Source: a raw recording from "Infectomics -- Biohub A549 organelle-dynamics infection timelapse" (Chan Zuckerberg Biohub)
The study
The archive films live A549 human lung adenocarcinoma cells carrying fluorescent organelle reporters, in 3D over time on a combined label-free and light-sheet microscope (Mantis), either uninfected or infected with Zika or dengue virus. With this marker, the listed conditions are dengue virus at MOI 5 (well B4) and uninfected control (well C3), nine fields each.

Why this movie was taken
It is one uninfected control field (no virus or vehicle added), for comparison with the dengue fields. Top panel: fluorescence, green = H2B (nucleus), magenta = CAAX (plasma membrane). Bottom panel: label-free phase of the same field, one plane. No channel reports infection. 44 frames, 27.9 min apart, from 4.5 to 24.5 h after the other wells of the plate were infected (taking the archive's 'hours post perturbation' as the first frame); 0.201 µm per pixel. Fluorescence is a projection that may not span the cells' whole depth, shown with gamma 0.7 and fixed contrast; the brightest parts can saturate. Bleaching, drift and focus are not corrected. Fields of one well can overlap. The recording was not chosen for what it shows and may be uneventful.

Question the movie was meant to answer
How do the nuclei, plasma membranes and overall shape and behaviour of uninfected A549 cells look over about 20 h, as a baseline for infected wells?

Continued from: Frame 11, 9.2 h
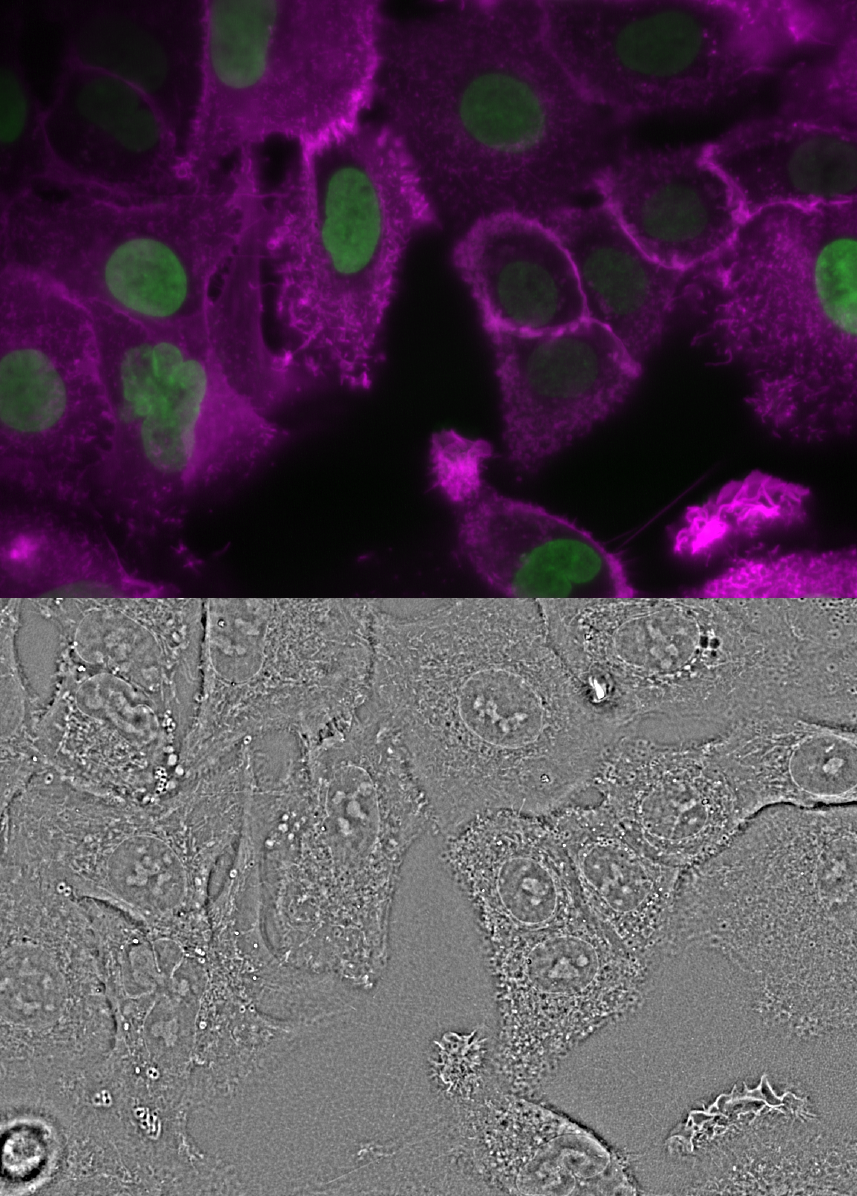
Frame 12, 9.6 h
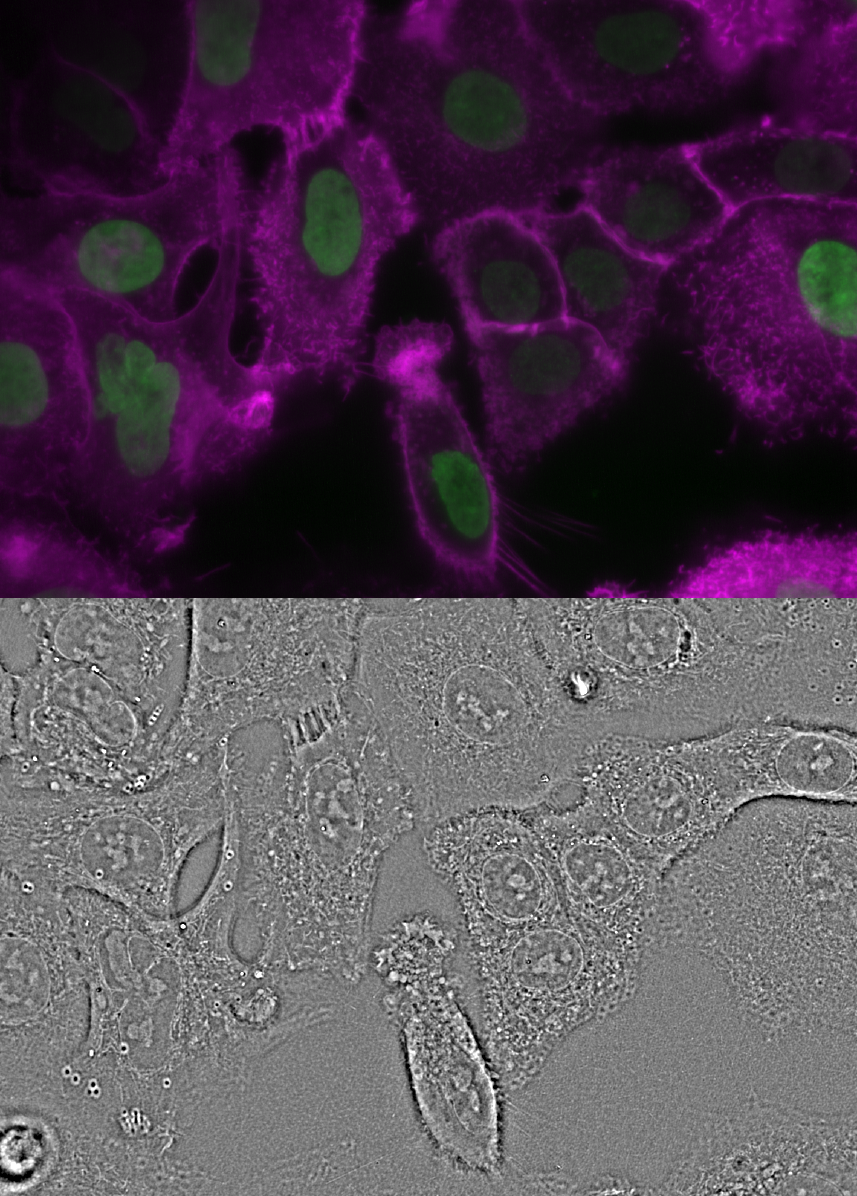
The notched cell has become a polarized migrator, heading toward the bright-nucleus cell across the gap. Its nucleus moved at least 20 µm relative to its neighbours in 28 minutes and stretched along the direction of travel, while the body narrowed to a spindle. The CAAX-rich tuft has opened into a fan with a thinner rim, so folded membrane is probably being spread as lamellipodium. Fresh retraction fibres trail from the opposite end, marking the rear. The notch has nearly vanished, so part of it was probably reversible deformation.

At the lower right, the ruffled sheet has disappeared, yet the cell body behind it remains, with a faint nucleus now visible; a separate cell made that transient protrusion.

The bright-nucleus cell is under strain at its borders: gaps have opened along its left side, and parallel strands bridge it to the cell above, probably adhesions stretched as the two pull apart. No mitosis is visible.

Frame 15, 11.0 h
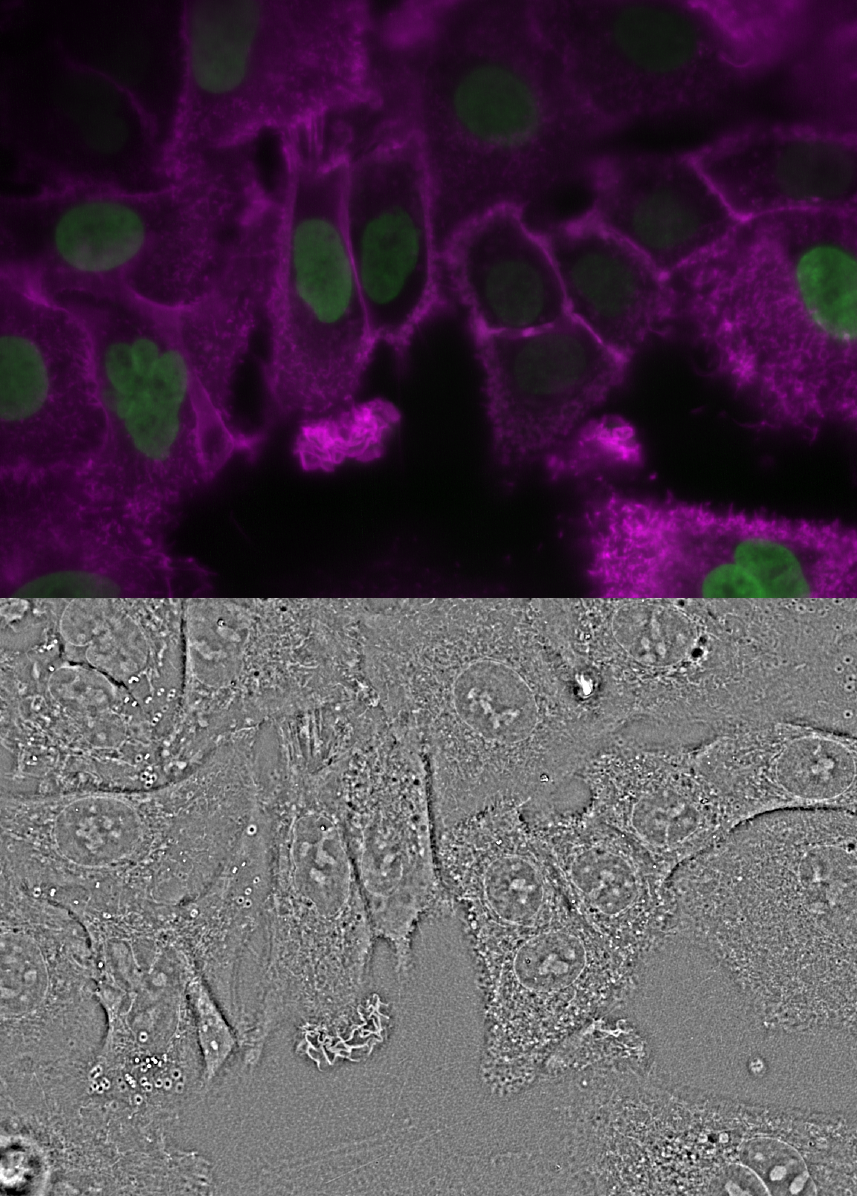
The notched cell has wedged itself into the cleft between the bright-nucleus cell and the upper compact cell, back in the sheet. Its nucleus advanced steadily, about 50 µm in 84 minutes at 15–19 µm per interval, with no pause on contact, so touching neighbours does not reliably stop this cell. By 10.5 h its rear had tapered to one CAAX-lined fibre, now largely gone, as expected when the last adhesions release. A straight CAAX border now separates it from the bright-nucleus cell, though junction strength cannot be judged.

The bright-nucleus cell has narrowed, and small knobs at its free edge at 10.5 h have grown into a broad, folded ruffle facing the open gap. Contact along its flank may have redirected protrusion there. Its other neighbours have spread to close one of the gaps on its far side.

A CAAX border can now be followed between the oval nucleus, the round one that overlay the lobed nucleus earlier, and the lobed nucleus itself, so these are two cells. The lobed nucleus nevertheless remains folded, so overlap never explained all of its shape.

At the lower right, the advancing cell reveals a double or deeply lobed nucleus; phase suggests two outlines, so it may be binucleate. No mitosis is visible.

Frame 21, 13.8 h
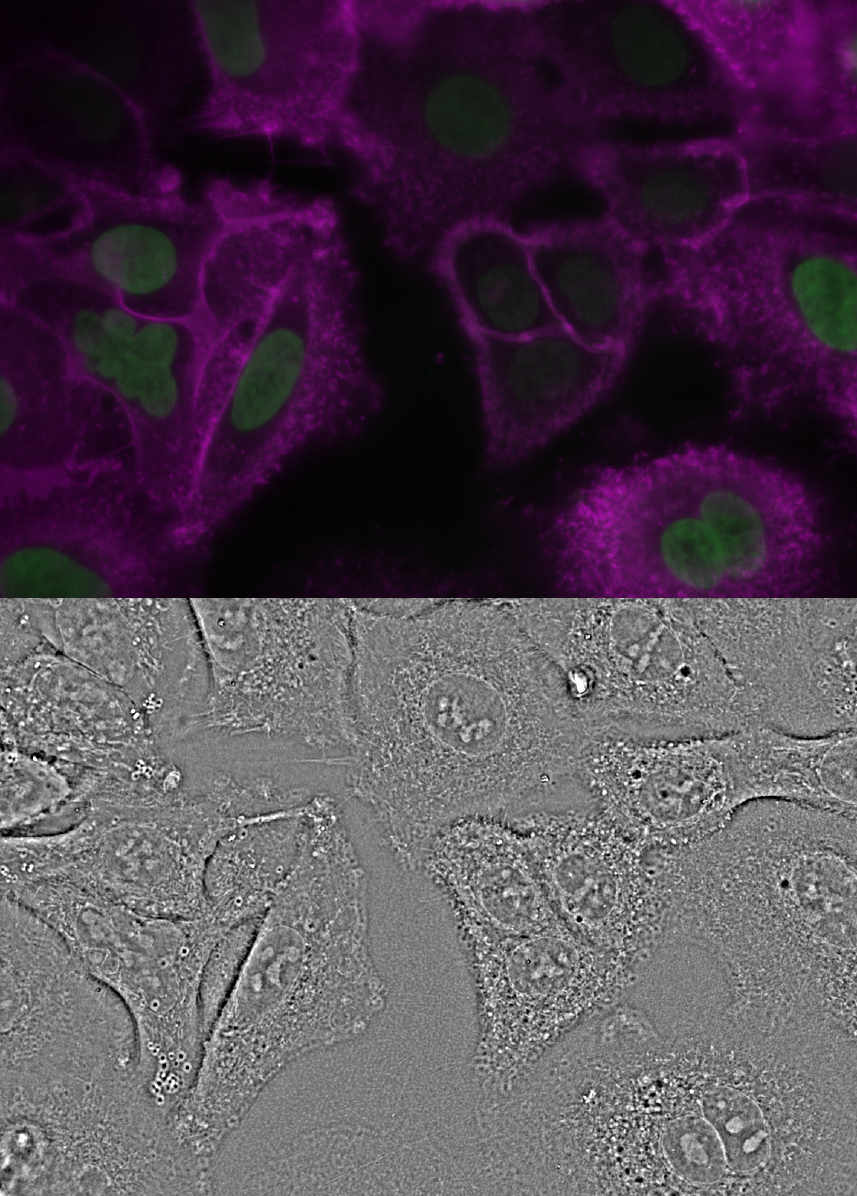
The notched cell used the cleft as a passage rather than a place to settle. From 11.5 h its nucleus moved up past the bright-nucleus cell, turned left, and squeezed along the cells' upper edges, its notch showing again on the way; by 13.8 h it has probably reached the left edge of the field, nearly 70 µm away. A cell-free corridor crossed by fine retraction fibres lies along its route, so contacts made at 11.0 h were weak enough to break.

The bright-nucleus cell, freed on that flank, folded its ruffle away by 11.5 h, moved about 20 µm away from the cleft, and spread a broad lamella into open ground. The compact trio, the original pair plus the daughter beside it, stayed put with continuous CAAX borders, consistent with firmer adhesion.

At the lower right, the advancing cell now shows two abutting nuclei, each outlined with nucleoli in phase, inside one CAAX-marked body with no border between them, strengthening the binucleate reading; failed cytokinesis or fusion could produce this. Its ruffles at 12.4 and 13.3 h were transient. No mitosis is visible.

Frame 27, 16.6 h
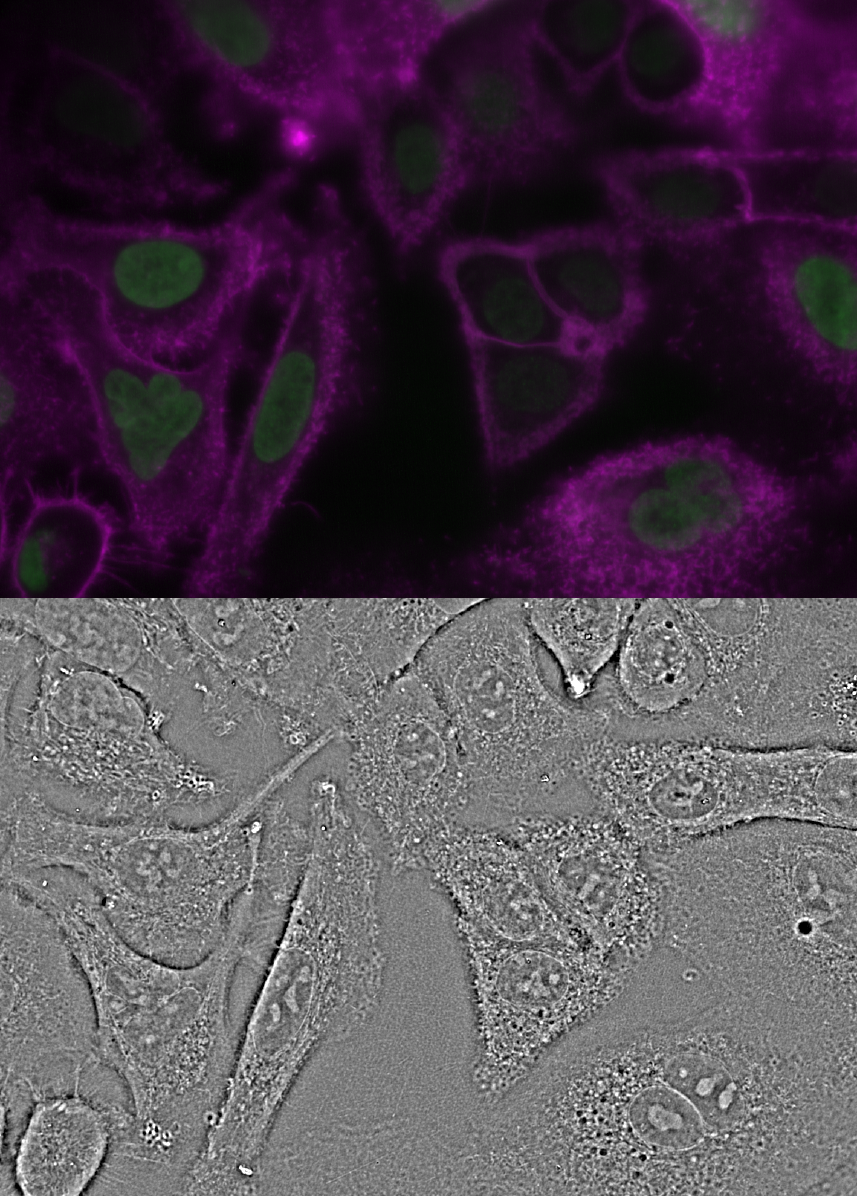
Three divisions occur in this interval, so proliferation is now what mainly changes the sheet. The large cell above the compact trio was still flat with nucleoli at 14.3 h. By 14.7 h it had rounded, with chromosomes in a ragged plate amid CAAX-lined retraction fibres, and by 15.2 h it was two daughters, which soon flattened and regained nucleoli. Its upper-right neighbour had chromosomes in a plate by 15.2 h and was dividing, with two small chromatin masses, at 15.7 h; its daughters are still respreading. At the lower left, a nucleus still in interphase at 15.7 h had given way by 16.1 h to a ragged chromosome mass in a rounded cell with retraction fibres. By 16.6 h the rounded cell in view holds one smooth, compact H2B mass at one side, so it is probably a new daughter, with its sister outside the field.

The lobed nucleus has become heart-shaped without condensing, so its lobes are partly deformable.

The bright-nucleus cell has withdrawn its lamella and narrowed, and the oval-nucleus cell has drawn out a thin process toward the upper sheet, probably a stretched adhesion. The binucleate cell keeps both nuclei.

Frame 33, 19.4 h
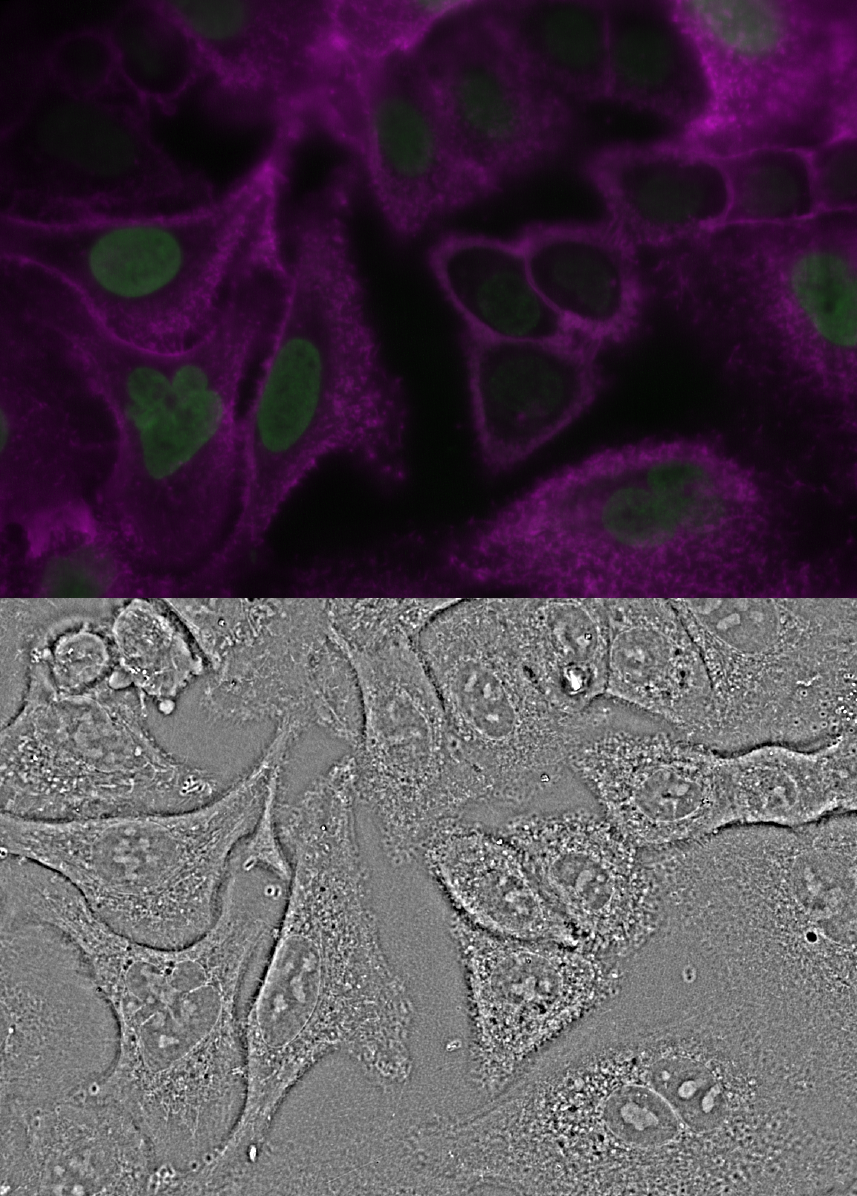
Proliferation continues: two more cells divide, and the earlier daughters rejoin the sheet. The elongated cell at the right edge had pulled out of view by 17.5 h, leaving taut fibres to its inner neighbour, and two round daughters appeared there by 18.0 h, the nearer one with a compact bar of chromatin. They have since flattened into a row with that neighbour, divided by straight CAAX borders; the fully visible daughter shows nucleoli again. At the upper left, a cell rounded by 18.9 h amid retraction fibres, its faint H2B gathered into a short bar, and is now two compact daughters, blebbed at the edge. Each holds its own chromatin mass, so the chromosomes have separated.

The lower-left daughter flattened within 28 minutes of 16.6 h and regained a single elongated nucleus.

The bright-nucleus cell has pushed a CAAX-rich lamella into the gap since 18.5 h, changing from spindle to triangle while its nucleus barely moved, so protrusion has not yet become migration. The oval-nucleus cell's stretched process still reaches the upper sheet; beneath it, a flat branch has narrowed by 19.4 h into a thin, nucleus-free spur toward the bright-nucleus cell, probably as contacts there pull apart. The heart-shaped nucleus and the compact trio persist.

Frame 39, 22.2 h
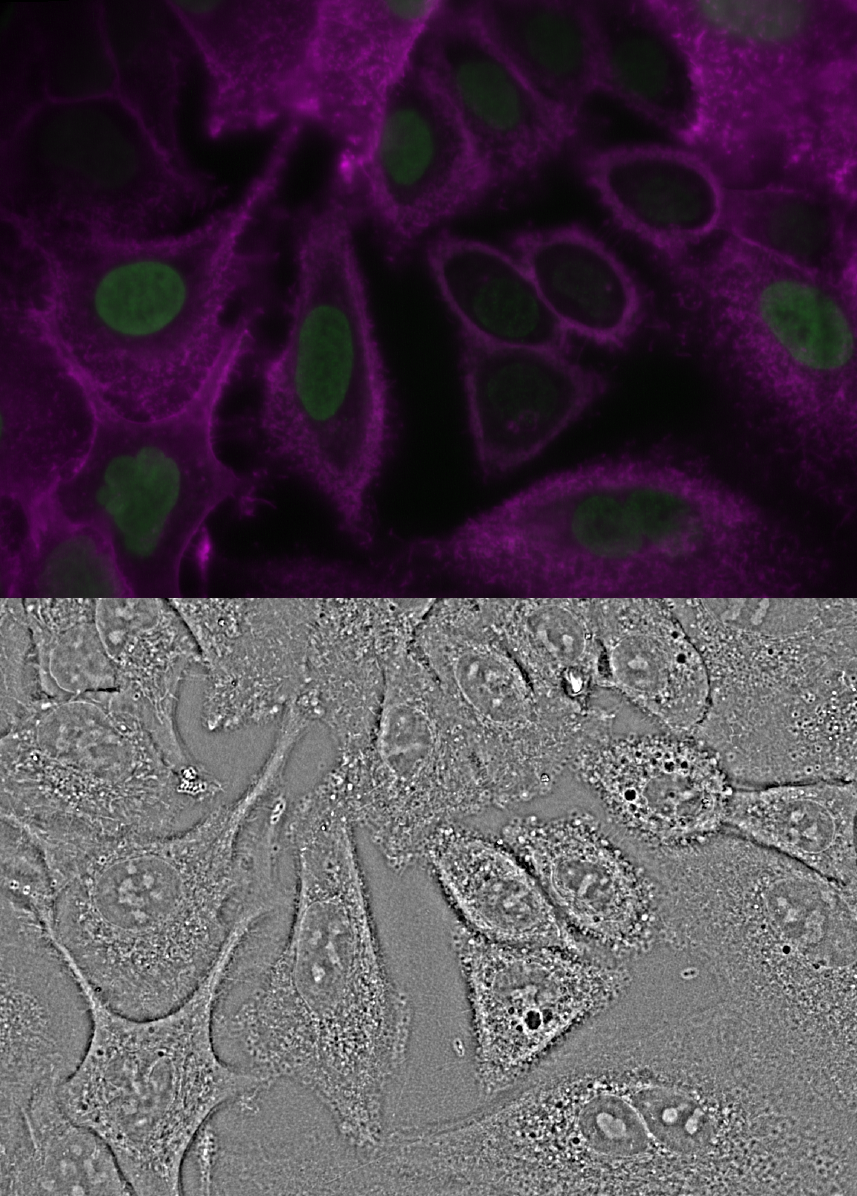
The bright-nucleus cell has turned protrusion into movement by releasing its rear. Its tail toward the lower-left neighbours had thinned to a cord by 19.8–20.3 h and was gone by 20.8 h, while the nucleus shifted roughly 8 µm away and the body became a spindle; actomyosin recoil after adhesion failure is the likely cause. CAAX-lined retraction fibres still link it to the heart-shaped-nucleus cell, which contracted from about 20.8 h into concave arcs between anchored corners. That nucleus moved about 15 µm, its projected area fell by about a quarter, and its clefts became shallower, while the oval nucleus next to it kept its size. The lobes are therefore deformable, probably squeezed as the cell contracts, though turning of the nucleus could add to this.

The oval-nucleus cell remains tethered to the upper sheet by its long process. The nucleus-free, CAAX-bounded spur beside it gathered into a spindle at 19.8 h, rounded by 20.3 h and vanished by 21.2 h, probably resorbed by a neighbour or lost into the medium.

The upper-left daughters have respread with nucleoli. Dark inclusions, probably vacuoles, have enlarged in the lower trio cell and in the cell at the row's inner end, which has compacted with its H2B still a smooth oval. Vacuolation therefore needs no virus here.

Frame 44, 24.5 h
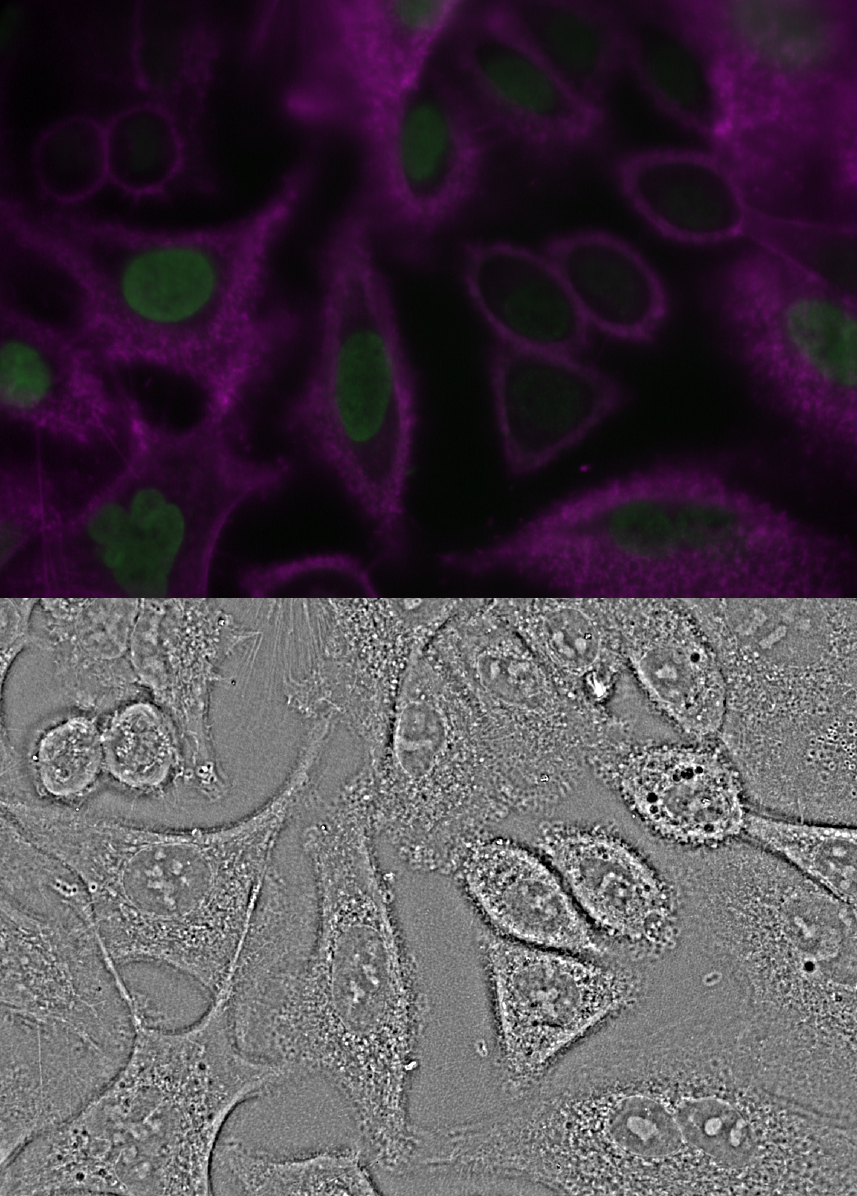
Proliferation continues to the end of the recording. The faint-H2B cell above the oval-nucleus cell was still spread at 23.6 h but already in mitosis: its H2B had broken into condensed clumps and phase had lost the nuclear outline. By 24.0 h it had rounded amid retraction fibres with chromosomes aligned in a bar, and it is now two round daughters, each with its own chromatin mass, meeting at a short CAAX border. Chromosome condensation therefore came before rounding, and alignment and separation took under an hour. At the left edge, a cell rounded by 23.6 h with radiating fibres, and a spread cell with a compact, bright nucleus now occupies that ground, probably a new daughter, although the chromosomes stayed out of view.

The heart-shaped-nucleus cell has drawn away from the oval-nucleus cell, opening a gap framed by two taut strands, probably surviving adhesions under actomyosin tension. Its nucleus has broadened and become deeply lobed again, so its earlier smoothing was temporary; the underlying abnormality persists. The bright-nucleus cell stays a spindle and has barely advanced.

The lower trio cell has lost most of its large dark inclusions since 23.6 h, so vacuolation there may be reversible, though one phase plane could miss them. In the row cell the inclusions have kept enlarging, yet its nucleus is smooth, with no sign of death.

